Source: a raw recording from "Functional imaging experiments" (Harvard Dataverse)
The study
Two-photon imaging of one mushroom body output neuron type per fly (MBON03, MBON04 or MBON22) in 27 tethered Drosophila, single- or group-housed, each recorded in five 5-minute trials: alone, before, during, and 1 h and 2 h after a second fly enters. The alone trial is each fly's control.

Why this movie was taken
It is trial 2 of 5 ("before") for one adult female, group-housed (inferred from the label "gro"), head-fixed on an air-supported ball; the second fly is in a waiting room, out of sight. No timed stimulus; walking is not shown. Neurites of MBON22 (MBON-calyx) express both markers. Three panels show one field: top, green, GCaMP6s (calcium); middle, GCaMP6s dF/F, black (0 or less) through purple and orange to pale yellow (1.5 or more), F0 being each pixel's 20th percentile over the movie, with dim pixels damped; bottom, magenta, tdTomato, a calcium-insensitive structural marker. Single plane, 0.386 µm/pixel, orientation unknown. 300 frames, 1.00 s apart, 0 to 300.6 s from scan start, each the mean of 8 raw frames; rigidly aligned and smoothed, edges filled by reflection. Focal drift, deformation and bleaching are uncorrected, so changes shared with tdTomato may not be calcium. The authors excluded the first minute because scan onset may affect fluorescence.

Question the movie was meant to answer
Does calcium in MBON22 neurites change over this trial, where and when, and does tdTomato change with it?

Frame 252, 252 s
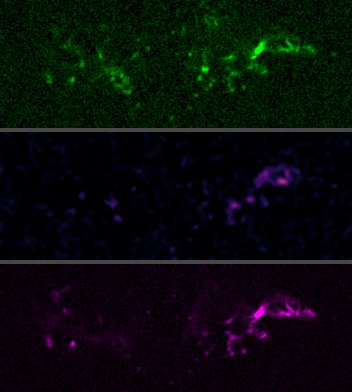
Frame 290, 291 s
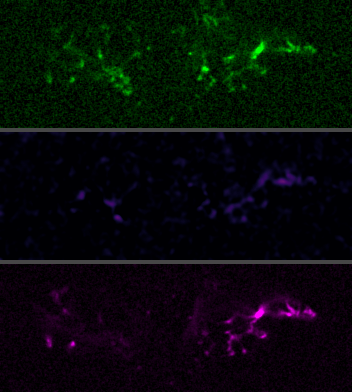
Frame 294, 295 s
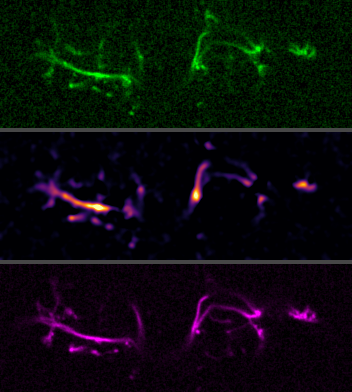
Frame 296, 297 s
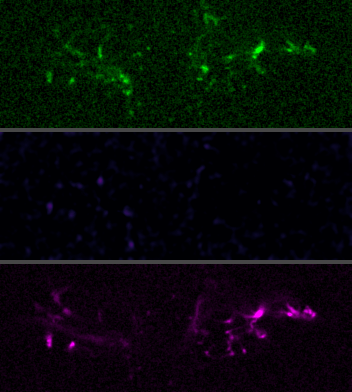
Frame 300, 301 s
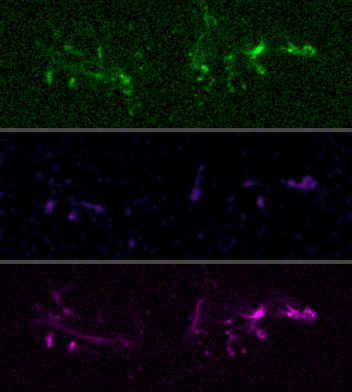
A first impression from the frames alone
Two interleaved sets of MBON22 processes shift GCaMP6s in opposite directions and hold it for tens of seconds. Seen: at 248 s only the loops and the two distant puncta stand above baseline in dF/F while nearly everything else is black, and tdTomato shows a familiar cut. The same pair stands out at 257 and 283 s. From the notes' matched-cut comparison, the tdTomato-poor set lost about 30 percent by 248 s and regained roughly half by 262 to 264 s. The tdTomato-rich set rose about a quarter and declined slowly. Established: bleaching does not reverse, and a change in laser power or gain would not raise one set while lowering another. Inference: two cells (perhaps left and right MBON22) or two compartments entered opposite, slow states with no timed stimulus. Non-rigid deformation is the main rival.

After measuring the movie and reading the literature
Interleaved neuron fibres can drift in opposite directions
In one fly, two intermingled sets of fibres that look like two separate neurons sometimes changed their calcium signal in opposite directions for tens of seconds, although across five recordings they moved the same way just as often.

Not tested, and not testable here: which cells these are, what caused the change, and whether another fly shows it.

MBON22 is a single cell in each hemisphere with terminals on both sides of the brain. Two such cells should interleave in one field, and the pixels are consistent with that. The ratio of GCaMP6s to tdTomato has two peaks in both arbors. Left puncta and right loops share 0.62-0.63; five of seven tdTomato-poor regions lie at 4.6-6.2, while two small ones (3.2, 2.2) and a hub (0.9) fall between.

From about 242 s the groups part. After background subtraction and comparison with frames showing the same tdTomato cut, all seven tdTomato-poor regions fall, to 0.65-0.77, and recover to 0.84-0.91. All three tdTomato-rich regions rise to 1.20-1.28 and drift back by about 280 s. The 9-s difference, about +0.50, never exceeded +0.07 in the preceding three minutes. tdTomato in the poor group is itself 3-13% low, so part of that loss may be focus, but residual displacement is at most 0.1 pixel and the change follows colour ratio in both arbors.

The first reader missed that the empty background drops by about a fifth in both channels between 240 and 244 s, evenly over the field, without a fall in tdTomato signal. It looks like stray light and exaggerates the blackness of the dF/F panel. Twelve other background drops had no consistent effect on either group, so it does not produce the shift. It may mark an unrecorded disturbance, so the shift cannot be called spontaneous.

In the same fly, opposite shifts were mapped in three of four other trials: same sign when alone and at 2 h, small and reversed in 'during'. In three of three events where both groups were in plane on both sides (before, 2 h, during), they moved oppositely in both arbors. But opposition is not a rule: of 109 clean 10-s windows, nine were opposite and nine went the same way, and trial-wide correlations run from -0.61 to +0.39. Before the event, left and right poor regions correlated only 0.26. The fair statement is partial independence, sometimes opposition.

Best reading: two cells (75%), perhaps left and right MBON22 (50%). An off-target cell or two compartments remain possible. Treadmill turning and single-cell labelling would decide.

The source paper was not found, and the record does not mention this. Nearest in print, larval output neurons keep odour laterality. What is left as new is partly independent slow calcium in adult MBON22 without a timed stimulus. If so, one mask over both cells would partly cancel their signals (inference).

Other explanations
1. Non-rigid motion or focus. For: A is poor in tdTomato and its tdTomato falls 3-13%. Against: A falls 23-35% in 7 of 7 ROIs in both arbors with B interleaved and rising; match distances lie within the earlier range; shift 0.1 px or less; loss follows colour ratio. About 8%.
2. Stray-light step or detector offset. For: begins in the same 3 s. Against: additive and uniform, already removed, and B goes up. Of 12 background drops in other trials (8 as large or larger), 1 showed A falling by more than 0.05, and there B fell too (-0.13, -0.10, during, 34 s, in the excluded first minute); the main event was -0.34 and +0.23. About 3%.
3. Laser power, gain or bleaching. Against: tdTomato signal steady, opposite signs, reversal. About 1%.
4. One cell type, two compartments, with tdTomato favouring some. For: also gives two colour ratios, and could also give coherent slow changes within a compartment. Against: both sets contain small swellings and fine fibres on both sides by eye. About 15%.
5. One set is an off-target neuron of the driver. For: seven- to ten-fold ratio difference between main ROIs. Cannot be excluded. About 25%.
6. Trigger, on top of the above: an unrecorded event (posture, walking, second fly or experimenter) that the background step may mark. The background fluctuates strongly in trials with the second fly free and hardly at all in the alone trial after its first seconds. About 50%. 'No stimulus' is not secure.

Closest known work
Nearest: PMC12889419 (preprint, opened by keyword): larval mushroom body; some output neurons keep odour laterality, and asymmetric activation biases turning. Same: left and right output neurons can differ. Differs: larva, odour-evoked. Left as new, if the reading holds: partly independent, sometimes opposite slow calcium in adult MBON22 without a timed stimulus.
PMC4273437 (opened by keyword): anatomy of adult MBON-calyx, one cell per hemisphere, bilateral terminals in the crepine. Same: cell type and arrangement. Differs: no activity in the passages read.
PMC6629933 (opened by keyword): adult ventrolateral protocerebrum neurons show contralateral inhibition to one-sided odour. Differs: cell class, stimulus-driven.
PMC10168698 (opened by keyword): walking raises activity brain-wide, some components mirrored left/right and turning-selective. A possible behavioural cause; no MBON22 pair in the passages read.
PMC10225628 (not opened; opening seen): larval calyx output neurons and odour intensity; different cells.

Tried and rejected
Whole-field background: removed, effect stays. Local shift of either arbor: 0.1 px or less. Background steps as a cause: 12 other drops, no consistent A/B effect. Antagonism as a rule: rejected, 9 opposite against 9 same-direction windows of 109, and correlations of mixed sign. Antagonism before the event in the main movie: absent. The 1 h trial: both sets and tdTomato fall together at 215-249 s, treated as motion.
Processing: the 8-frame averaging cannot make a change lasting tens of seconds. Rigid alignment on tdTomato could leave local shifts, tested above. Matching on tdTomato favours B, whose tdTomato is strong, and constrains A less, so a small part of the A loss (3-13%) may be focus. dF/F with the 20th-percentile baseline was not used. Raw 8 Hz data were not available; display values were converted back with gamma 0.8 and zero offset assumed, so percentages may be slightly off.

